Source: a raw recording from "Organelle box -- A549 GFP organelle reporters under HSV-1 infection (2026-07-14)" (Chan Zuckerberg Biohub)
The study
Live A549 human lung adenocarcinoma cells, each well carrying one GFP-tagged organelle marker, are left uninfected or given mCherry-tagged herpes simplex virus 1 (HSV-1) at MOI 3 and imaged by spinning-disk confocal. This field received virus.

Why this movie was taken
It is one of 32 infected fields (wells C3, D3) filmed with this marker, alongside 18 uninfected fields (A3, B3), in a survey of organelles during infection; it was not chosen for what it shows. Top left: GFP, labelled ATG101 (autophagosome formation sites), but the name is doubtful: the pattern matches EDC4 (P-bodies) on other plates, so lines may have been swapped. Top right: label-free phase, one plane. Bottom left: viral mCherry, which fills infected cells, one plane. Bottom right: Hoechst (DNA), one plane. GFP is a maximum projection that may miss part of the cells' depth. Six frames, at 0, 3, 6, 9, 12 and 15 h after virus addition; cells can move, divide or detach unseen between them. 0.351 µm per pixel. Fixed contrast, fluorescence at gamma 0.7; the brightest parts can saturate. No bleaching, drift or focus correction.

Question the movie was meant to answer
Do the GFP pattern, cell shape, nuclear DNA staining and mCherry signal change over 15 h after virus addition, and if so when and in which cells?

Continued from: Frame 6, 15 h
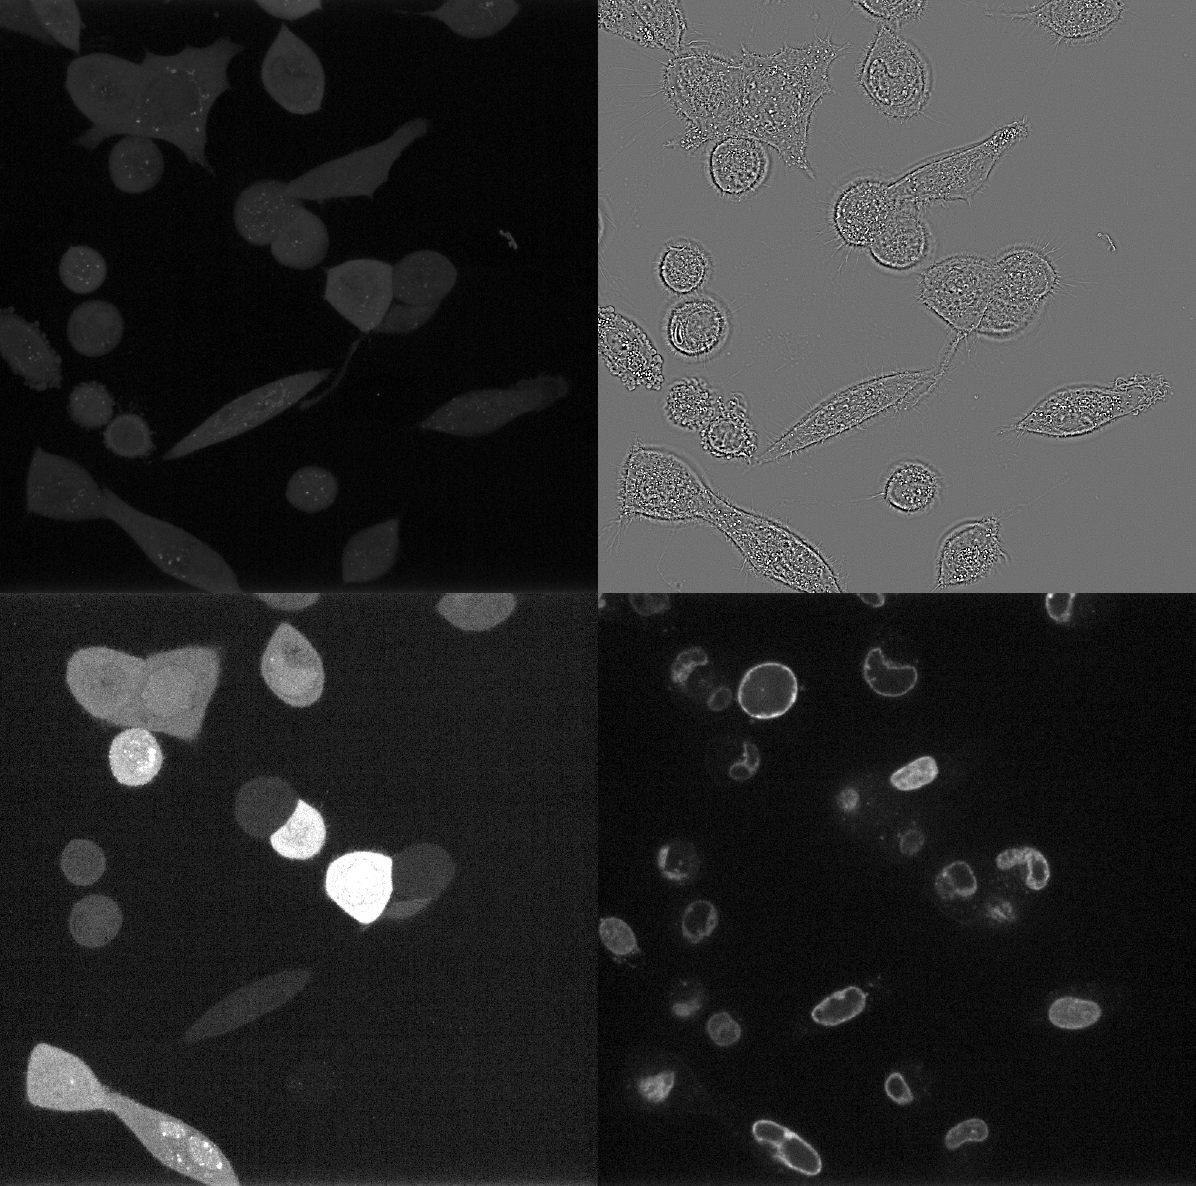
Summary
HSV-1 infects these A549 cells asynchronously: viral genes switch on, replication probably expands in the nucleus, and host chromatin is pushed outward. At 0 h the cells were spread, with textured nuclei and GFP puncta. By 3 h several had retracted, without detectable mCherry. At 6 h a few cells expressed mCherry, and several of these had hollowed nuclei. By 9 h about ten were positive. From 9 to 15 h new cells turned on while most established ones brightened; onsets differing by more than 3 h are known for HSV-1 at similar dose (PMC5671993). The large upper-left cell's ragged nuclear rim became a smooth ring and the nucleus swelled from about 230 to 390 µm² in cross-section. In the long cell, mCherry clumps in the Hoechst-poor lobes at 9 h grew to fill them by 15 h, probably marking viral protein in or around replication compartments. GFP passed through a stage of branching strands in several infected cells. Some cells stayed mCherry-negative with textured nuclei. No burst of cell lysis was visible by 15 h.

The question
MCherry and Hoechst clearly change: mCherry appears at 6 h and spreads and strengthens through 15 h, while nuclear hollowing begins by 6 h, is found mostly in cells that are positive or soon become so, and was not seen in two uninfected fields. Shape changes from 3 h. Cell cover halves by 15 h here, whereas uninfected cells spread to about 90% of the field, so retraction goes with virus exposure even though it also occurs in mCherry-negative cells and can reverse. Puncta thin out from 0 to 6 h in infected and uninfected fields alike, so that decline is not specific; from 6 to 15 h their density recovers in infected fields, partly because cells shrink, but not in uninfected ones. Diffuse GFP falls by about half, including in the persistently negative spindle at far right, yet nearly holds in uninfected fields. Blocked replacement of the protein could explain this, since in fibroblasts vhs removes about 30% of host mRNA per hour soon after entry (PMC7925104), with bleaching adding to it. The tagged protein's identity remains uncertain.

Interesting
1. Chromatin displacement can precede reporter detection. The central spindle had dark nuclear lobes at 12 h and faint mCherry only at 15 h. Replication may begin before the reporter becomes visible. Moderately sure, given single-plane imaging; test with ICP8 staining, labelled viral DNA and a polymerase inhibitor.

2. The GFP-tagged protein forms transient strands: in the lower-left cell at 6–9 h, the bright rounded cell at 9 h, the top-right cell at 12 h and the central spindle at 15 h, giving way to dots or clumps where followed. Similar strands appear in two other infected fields and were not seen in uninfected ones. The strands are clear; that they are P-bodies or autophagy-related structures strung along microtubules or membranes is a guess. Test with DCP1A, EDC4, LC3 and tubulin staining, nocodazole and a vhs-null virus.

3. The pear-shaped cell's nucleus stays indented at 12–15 h around a rounded, mCherry-poor patch. A juxtanuclear organelle cluster or viral assembly region may be pressing on it. This is a guess from one cell; test with Golgi, centrosome and viral glycoprotein markers, plus nocodazole.

